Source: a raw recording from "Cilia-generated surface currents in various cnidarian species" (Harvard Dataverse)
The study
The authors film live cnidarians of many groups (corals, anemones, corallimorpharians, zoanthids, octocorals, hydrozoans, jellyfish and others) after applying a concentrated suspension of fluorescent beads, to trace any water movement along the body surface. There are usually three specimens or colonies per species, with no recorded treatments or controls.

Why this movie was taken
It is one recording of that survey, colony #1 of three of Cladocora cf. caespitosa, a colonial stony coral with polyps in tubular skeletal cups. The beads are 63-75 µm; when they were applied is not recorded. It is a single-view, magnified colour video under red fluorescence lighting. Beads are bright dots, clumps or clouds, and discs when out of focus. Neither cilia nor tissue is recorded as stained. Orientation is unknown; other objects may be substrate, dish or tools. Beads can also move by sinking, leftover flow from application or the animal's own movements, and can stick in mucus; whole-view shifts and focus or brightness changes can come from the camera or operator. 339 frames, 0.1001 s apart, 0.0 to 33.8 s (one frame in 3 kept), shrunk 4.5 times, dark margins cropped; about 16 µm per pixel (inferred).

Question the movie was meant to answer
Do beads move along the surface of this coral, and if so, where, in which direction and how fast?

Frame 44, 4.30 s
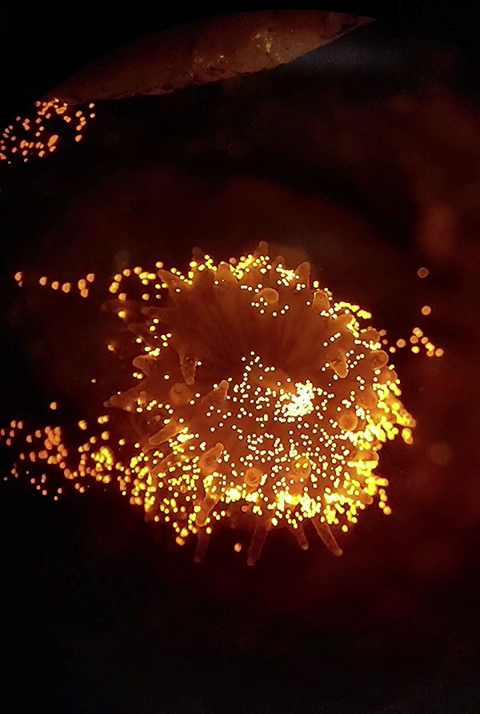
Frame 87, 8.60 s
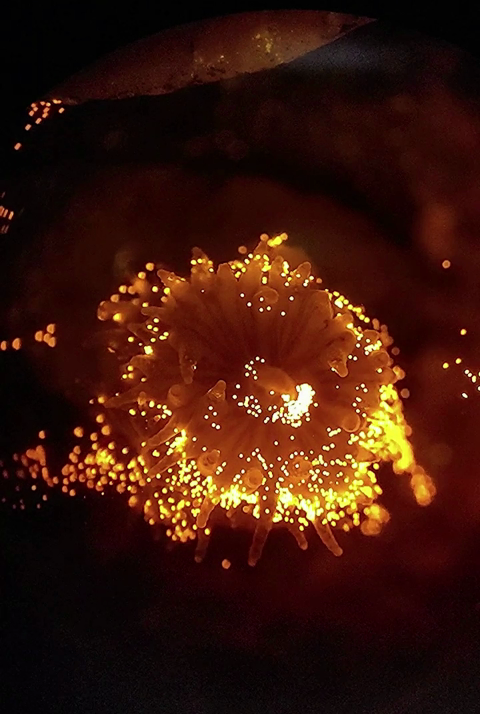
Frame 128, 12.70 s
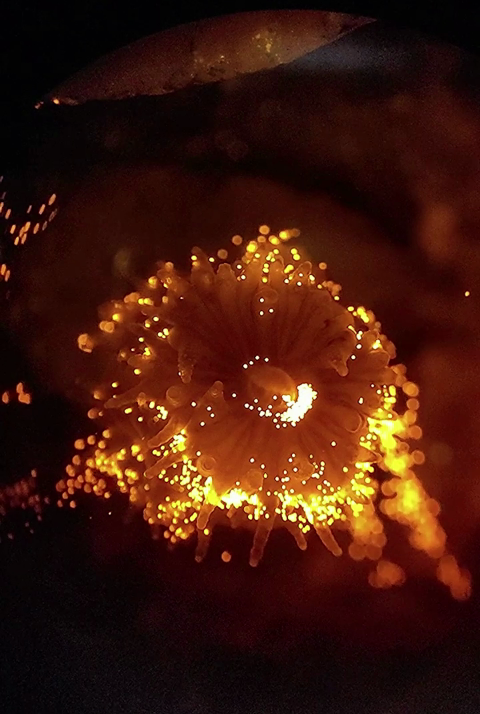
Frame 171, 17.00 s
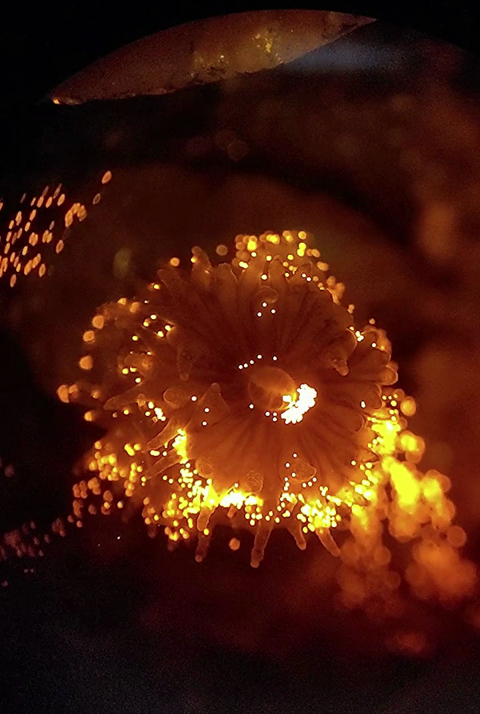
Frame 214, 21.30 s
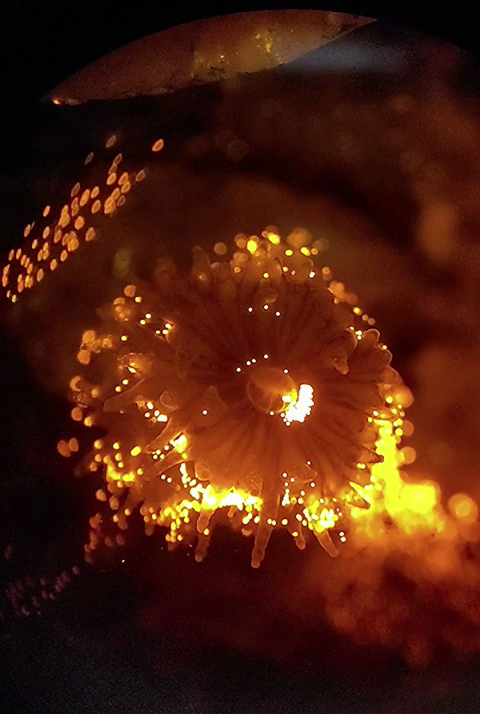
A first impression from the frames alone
An exported bead leaves the rim, stops and travels back toward the polyp. One isolated defocused bead moves away from the tentacles at about 3.8-6.7 s, nearly stops at about 7.7-9.6 s, then retraces much of its path toward the crown by about 20 s. Simple sinking or steady outward flow does not predict a reversal. It may be caught in a recirculating cell driven by the disc's outward current, or the leftover background flow may have changed direction. If the former, material swept off the disc can be offered again to the tentacles, which matters for feeding and cleaning. The notes mention beads edging back on another flank but not this out-and-back path.

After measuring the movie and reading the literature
A bead leaving a coral's rim loops back
One tracer bead that left the tentacle rim of this coral slowed to a stop about 0.6 mm out and came back to slip behind the crown, and several beads at the rim of a second colony made similar hairpin turns, although most beads that leave do not come back.

What cannot be tested comes first: there is no control with stilled cilia and no side view, so neither the cause of the flow nor true depth is known.

A bead that leaves a coral's tentacle rim might be expected to sink or drift off. Here one bead does neither. Tracked without a break, it leaves a short tentacle tip at about 260 um/s, stops about 0.6 mm out at 8.5 s and comes back at up to 70 um/s until 21 s. The camera is steady. The path is an open loop, and its disc grows threefold in area, so depth changes as the sideways motion reverses. It ends eclipsed behind the rim, so it is not seen to be offered to the tentacles again.

This is not the usual fate. Of 73 tracks going outward past the crown, 6 retreat by 8 px or more, and at the bottom only this one of 8.

The obvious rival is leftover flow changing direction. Far upper-left beads do reverse sideways at about 10 s, just as this bead does. Yet as it comes back, beads on both flanks move the opposite way and faster. The movie also holds a partial repeat: four more beads leave the same notch at about 24-32 s, after the far flow has reversed, and slow along almost the same curve. The outward leg is thus local and repeatable, 5 of 5. The return is not: one bead completes it and another turns by about 3 px before the movie ends, while touching a neighbour that only slows. That second bead stays in focus where the first blurred, so the two do not share one depth path.

Colony #2 gives the better support. Nine tracks follow one hairpin at its rim for about 26 s, six of them on both legs, rising 30-46 px and falling 19-25 px before they dim. None is seen to reach the rim again. Colony #3 shows none, though the search there was weak.

A small circulation at parts of the rim is the best reading, about even odds. Depth-varying leftover flow, a passive eddy or a clear mucus strand remain possible. In related animals the stalk moves beads toward the disc; for this coral that is inference.

I found no such return in the passages read of the source paper. Vortices of 200-500 um are known in Porites and around black coral polyps, so this is a new setting for a known kind of flow. Side views, fine tracers and ciliary arrest would decide.

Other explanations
1. Leftover background flow changing direction, about 25% as main cause. For: far upper-left vx flips at about 10 s, as does the bead's; flow clearly unsteady. Against: the y reversal is opposite to both flanks; left beads' vx flips later and right beads' vx stays positive; outward leg the same after the flip. A depth-dependent background would evade these checks, since the beads compared may lie at other depths.
2. Passive eddy behind the polyp in leftover flow, about 15%. For: also gives a local cell. Against: outward leg unchanged after far flow reversed. In colony #2 far flow keeps roughly one direction while the hairpin lasts, so there it is not excluded.
3. Invisible mucus strand, about 10%. For: A-D share one path and bunch up at its end; A and B nearly touch. Against: no thread visible at gain 3 (cannot exclude a clear one); bead 1 follows an open loop.
4. Settling alone: fits growing blur, not a stop and return.
5. Two beads, relinking, camera shift: excluded.
Projection: a single view flattens depth. Projection can make an open 3D path look like a retrace (it did for the first reader), and can turn a helical or sinking path into a loop, but cannot by itself make one continuously tracked bead reverse on both image axes. Nothing was averaged; keeping 1 frame in 3 and shrinking 4.5x does not affect a 20 s path. Excerpting matters: this movie ends at 34 s, so the fates of A-D are cut off.

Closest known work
Nearest: PMC7200650 (opened, passages; Porites lutea): ciliary vortices about 200 um across in fast and 500 um in slow flow, absent with arrested cilia. Same: local vortex of similar size. Different: next to the tissue of a massive coral, 5 um particles, with control. Left as new: beads turning back off the tentacle rim of a large-polyp coral, 1 bead fully in colony #1 and 6 tracks with both legs in colony #2, cause unproven.
PMC13319206 (opened, passages; black corals): flow to the mouth then out along tentacles, counter-rotating vortices between neighbouring polyps; closest geometry, different order.
PMC13111671 (source paper, opened, passages): same colonies, no rim loop found.
PMC10038146 (abstract only; gorgonians): recirculation downstream in imposed flow, the passive rival.
PMC12377810 (abstract only; pulsating corals): ejected flow balanced by inflow, driven by muscle.

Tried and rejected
Camera drift, splices, repeats: none. Switch to a second bead: no. Exact retrace: rejected. Reversal shared by all free beads: rejected for y, partly true for x. Visible tether: none seen. General return of exported beads: rejected, 6 of 73. Shared sinking of bead 1 and A: not supported. Automatic U-turn search: finds this bead, gives many false or over-colony hits in colony #3, and missed the broad colony #2 hairpin, found from the track map. Signed radial-flow table mixes beads stuck to tentacles; not used.

